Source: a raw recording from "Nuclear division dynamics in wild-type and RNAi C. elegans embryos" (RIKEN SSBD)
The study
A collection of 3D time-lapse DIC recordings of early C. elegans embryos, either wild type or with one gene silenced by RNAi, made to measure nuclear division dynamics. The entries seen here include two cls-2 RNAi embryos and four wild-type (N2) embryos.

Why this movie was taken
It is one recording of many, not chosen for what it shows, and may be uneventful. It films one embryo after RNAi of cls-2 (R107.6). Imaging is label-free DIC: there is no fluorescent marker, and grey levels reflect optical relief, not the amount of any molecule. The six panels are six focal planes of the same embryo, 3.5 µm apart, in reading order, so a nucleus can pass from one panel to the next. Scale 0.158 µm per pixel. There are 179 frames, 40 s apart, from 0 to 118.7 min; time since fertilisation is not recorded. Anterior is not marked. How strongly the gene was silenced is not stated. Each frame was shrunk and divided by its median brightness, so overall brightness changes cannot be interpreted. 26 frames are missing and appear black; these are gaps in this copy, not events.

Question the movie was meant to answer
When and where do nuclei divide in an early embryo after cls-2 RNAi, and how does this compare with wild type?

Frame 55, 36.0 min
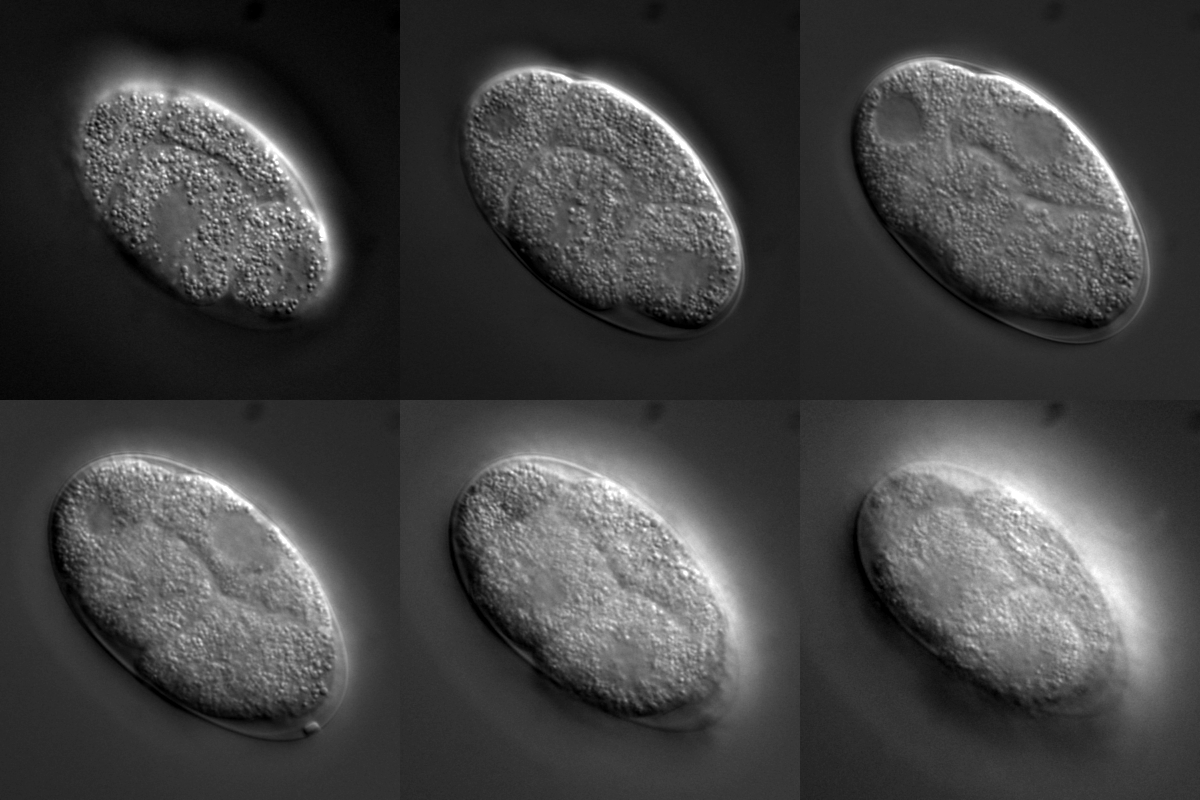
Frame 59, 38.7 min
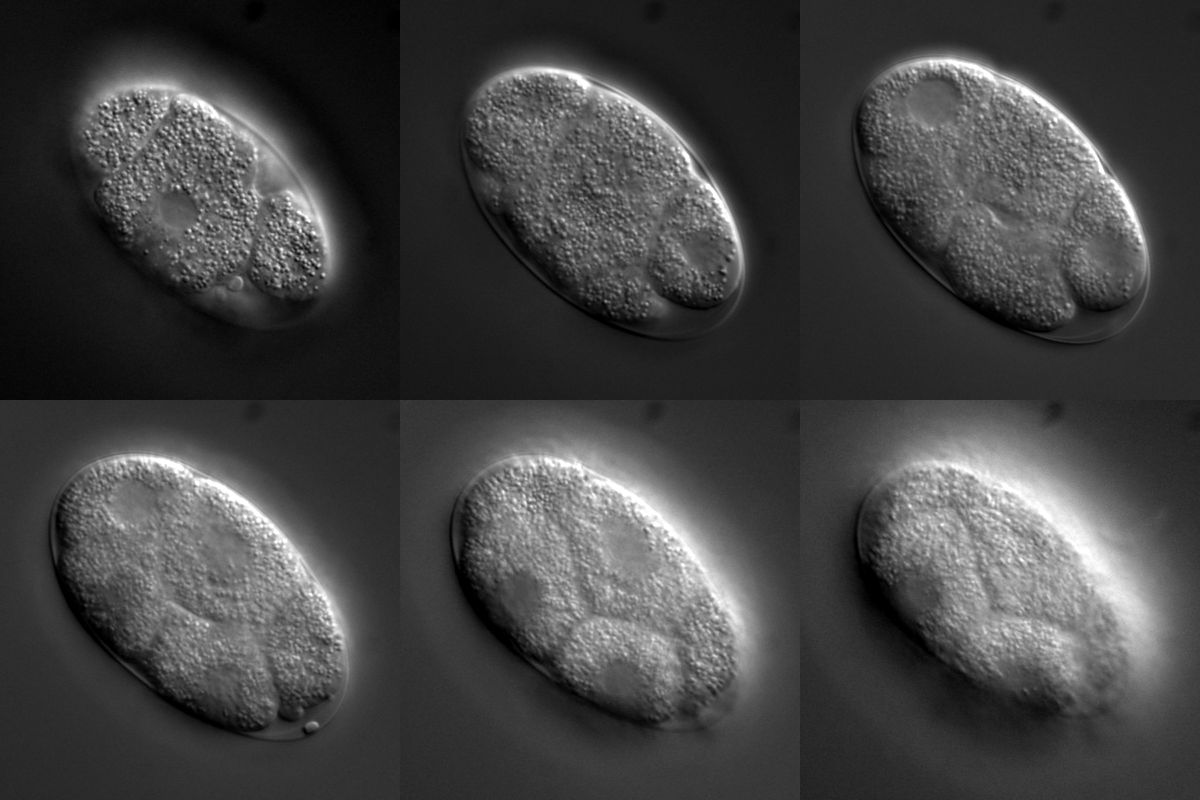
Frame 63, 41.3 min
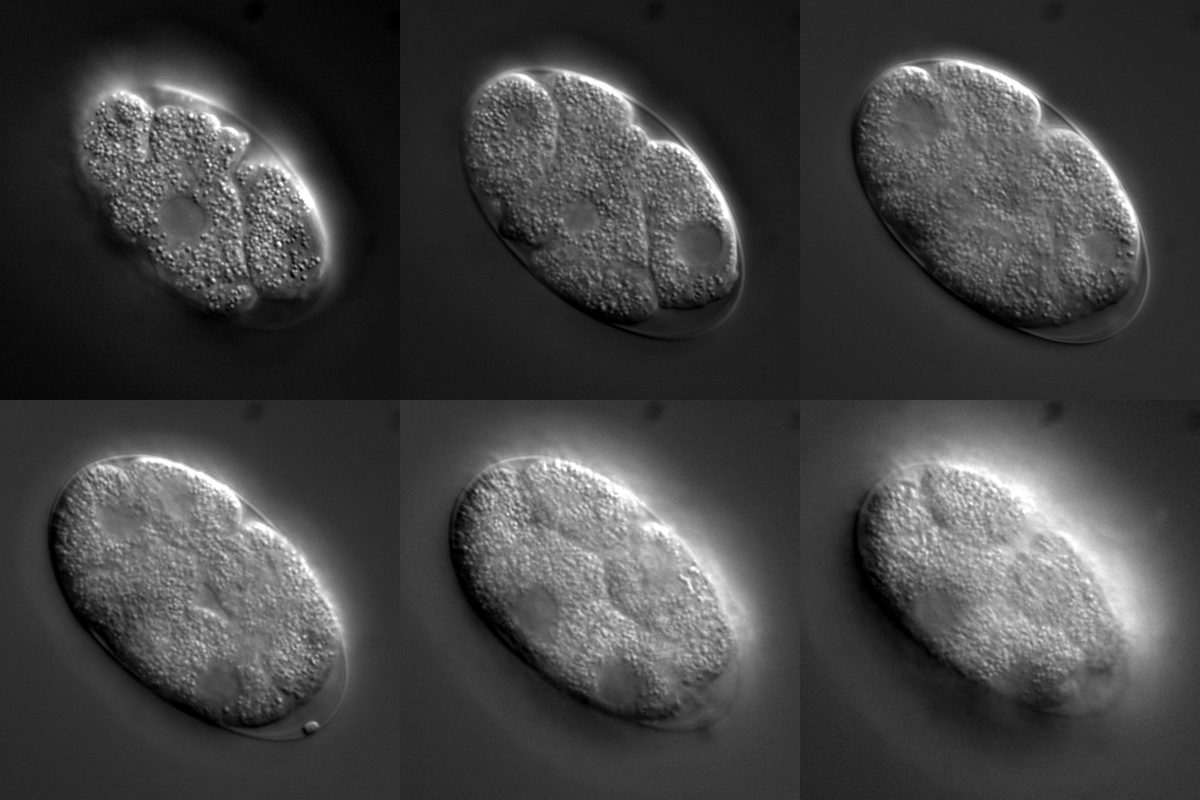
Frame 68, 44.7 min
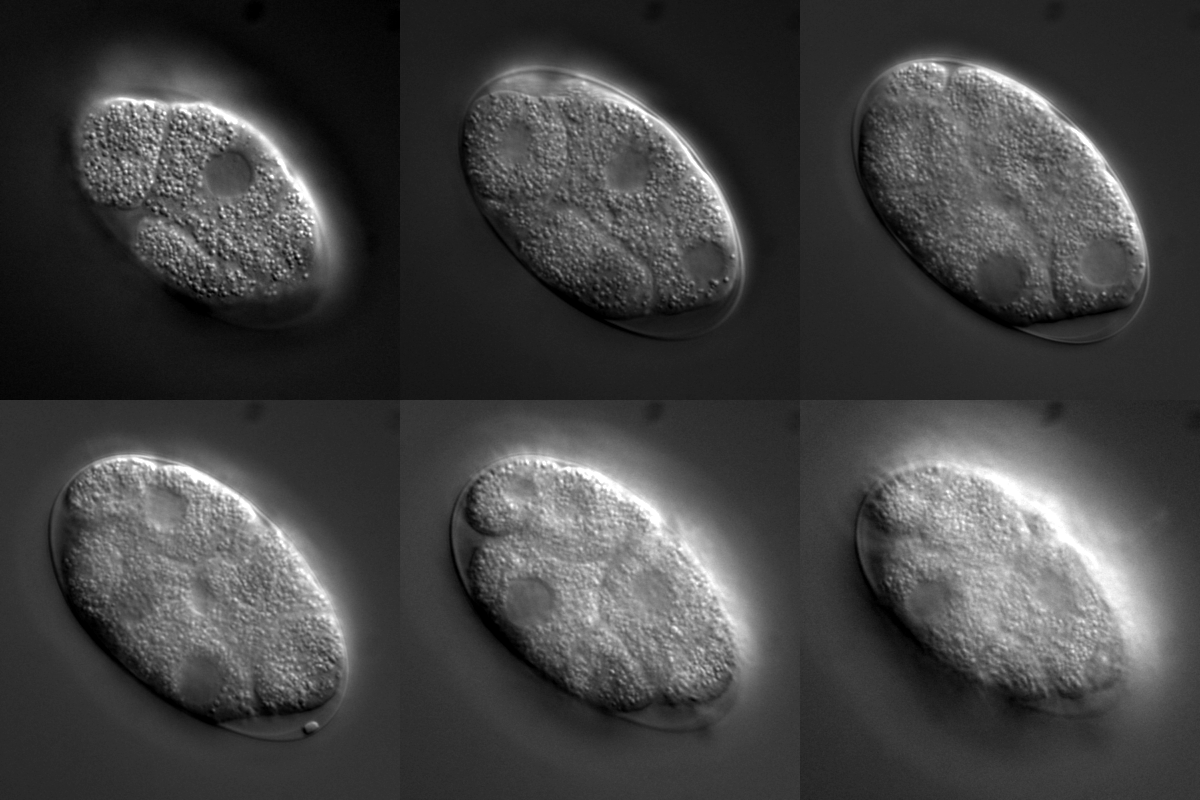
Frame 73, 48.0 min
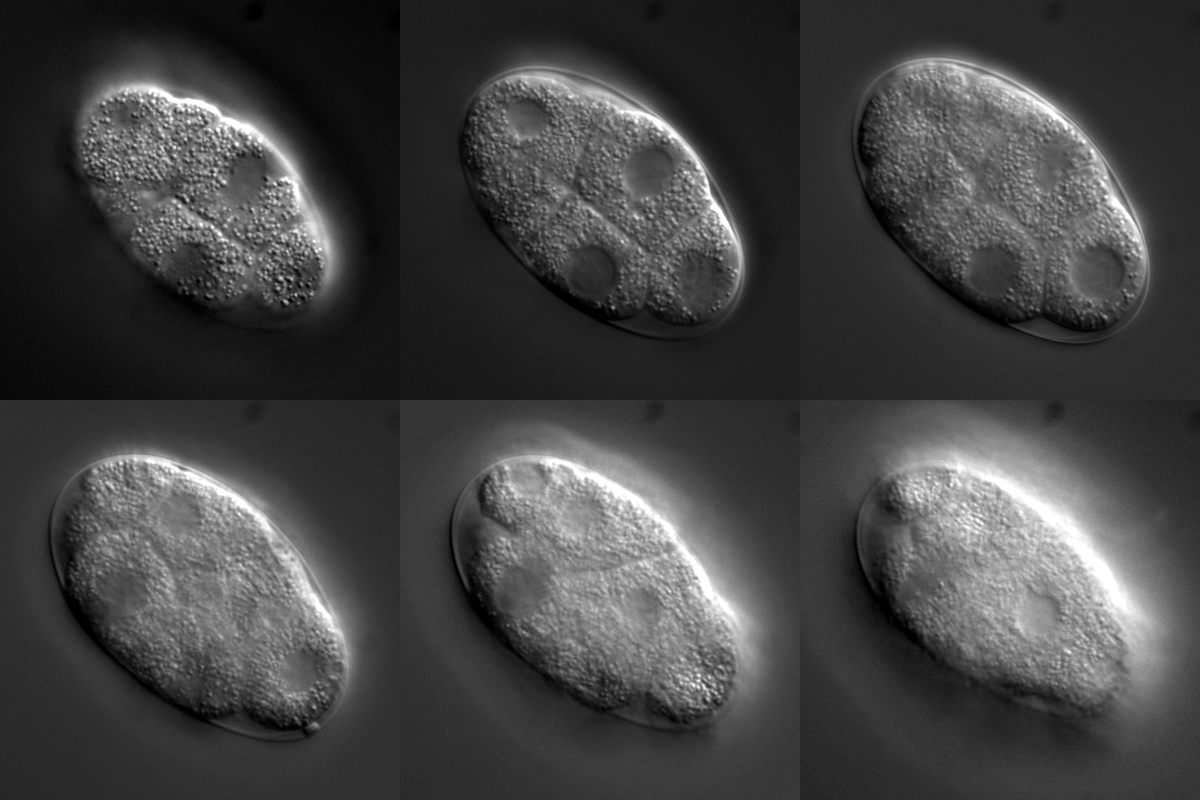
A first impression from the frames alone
Scalloped cell margin just before this cell shifts ventrally. Seen: at 40.7–41.3 min the ventral-facing edge of ABp's upper daughter carries several small rounded lobes. By 44.0 min the margin is smooth, and the nucleus lies about 8 µm farther ventrally. Known: in wild type the left ABp daughter moves during early chiral rearrangements. Inference: the lobes may be protrusions or blebs at a leading edge, so this cell may be actively crawling and not just carried by a rolling embryo. A membrane wrinkled by shrinking contact is the alternative. The notes describe the roll but not this edge.

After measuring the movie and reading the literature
Lobed cell edge beside a dividing neighbour's groove
In one early worm embryo a cell's edge becomes lobed for about three minutes, in the groove of a dividing neighbour, before its nucleus moves that way; this resembles a protrusion already described in normal embryos, though small blebs also appear on other edges.

Two limits come first. No test of active crawling is possible: these are label-free images every 40 s, without actin, membrane or perturbation. And the order that makes the finding attractive, lobes before movement, was not reproduced in the second cls-2 embryo.

The edge itself is real. In one cell of one embryo the top plane shows a bulge at frame 61, a lobe about 4 µm wide at 62, about three lobes at 63, flattening at 65 and a smooth margin at 67. It is visible in raw brightness and faintly in the next plane, so neither contrast processing nor one focal plane made it. The nucleus then moves 8.2 µm ventrally, mostly after frame 64, while three other AB-lineage nuclei move under 3 µm. The embryo is not simply rolling.

The reader missed the setting. The neighbouring EMS cell divides then, and its furrow opens at frame 61 at that position. The lobes lie in this groove. In all four embryos with a usable view, this one included, ABpl wedges into the EMS groove. The wedge is scalloped in both cls-2 embryos and smooth in both judgeable wild types; two other wild types could not be judged.

Timing is mixed. In RNAi 02 the nucleus had moved about 4.4 µm by the time the scallops appeared. In one wild type wedge and nucleus advanced together; in the other the wedge came first.

The nearest paper opened describes the wild-type event: ABpl forms a lamellipodium into the groove of the dividing EMS cell before it migrates, and associates with MS (PMC8484649). A protrusion of this known kind is the best reading, at about 65%.

Evidence against is substantial. Blebs appear at three or more other sites in frames 59-63, and one wild type has lobes elsewhere. The ventral lobes are rounded and their tip does not advance. Some may be ordinary blebbing after division, and part of the notch may be the EMS furrow seen from above.

What might be new is only the scalloping after cls-2 RNAi. CLS-2 limits membrane ingression in oocytes (PMC7571700), but two embryos against two, unblinded and with different views, cannot establish an effect, and outline roughness did not separate the genotypes.

Conclusion: a correctly seen event, most likely ordinary wild-type behaviour, with cause untested and no demonstrated effect of cls-2.

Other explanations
1. General blebbing of free surfaces after the AB division, with no migratory role (about 22% as the whole account; probably part of it). For: three or more other bleb sites in frames 59-63; small dark lobes on another cell edge in wild type N2_030131_03, frames 51-54. Against: ventral lobes are larger, longer-lived and in the EMS groove.
2. The notches are the EMS furrow or the tops of E and MS seen in the top plane, not ABpl membrane (about 10%). For: the furrow lies within about 10-20 px of the main notch, and no ABpl/E border is visible in plane 1. Against: the lobed cytoplasm is continuous with that around the ABpl nucleus in plane 1. A membrane marker would decide it; none exists here.
3. Membrane wrinkled by shrinking contact, or rigid rolling (about 3%). Rigid rolling is contradicted by the tracks. Wrinkling is not directly tested, but lobes project into an opening gap.

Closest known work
PMC8484649 (opened): nearest. Wild-type ABpl lamellipodium enters the EMS groove before ABpl moves and associates with MS; E-cadherin there is Wnt-polarised. The Figure 4A caption says it shows this. Same: cell, place, approximate time. Differs: fluorescence, Wnt RNAi, a lamellipodium and not rounded lobes, no cls-2 RNAi. It cites Pohl and Bao 2010 for the movement (not found in the search, not opened). Left as new: only the unproven scalloping after cls-2 RNAi.
PMC7394549 (passages): chiral flows and spindle skew in AB-lineage divisions; this protrusion is not in the passages read.
PMC7571700 (passages): losing CLS-2 increases membrane ingression in the oocyte cortex; same gene, different cell and shape.
PMC10569601 (abstract only): microtubules oppose cortical ingression in oocytes.

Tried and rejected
Outline roughness, planes 1-2, six movies: plane 1 fails its positive control (2.24 px before, 2.43 after, in the movie with visible lobes; RNAi 02 fell from 2.48 to 2.32); plane 2 rises mainly with furrows. No genotype difference shown.
Hull-deficit depth: noisy, no clear onset.
Radial map: used only by eye for furrow onset; its percentiles are contaminated by an artefact near -75 degrees.
P2 track: hops, discarded.
Extra nuclear tracks in RNAi 02 and two wild types: run to test order; they did not reproduce a clear lobes-first order in RNAi 02.
Display: crops were local-contrast normalised, which exaggerates edges, but lobes are visible in raw brightness. There is no projection or averaging. Planes 3.5 µm apart and 40 s frames can hide thin lamellae and lobe turnover.

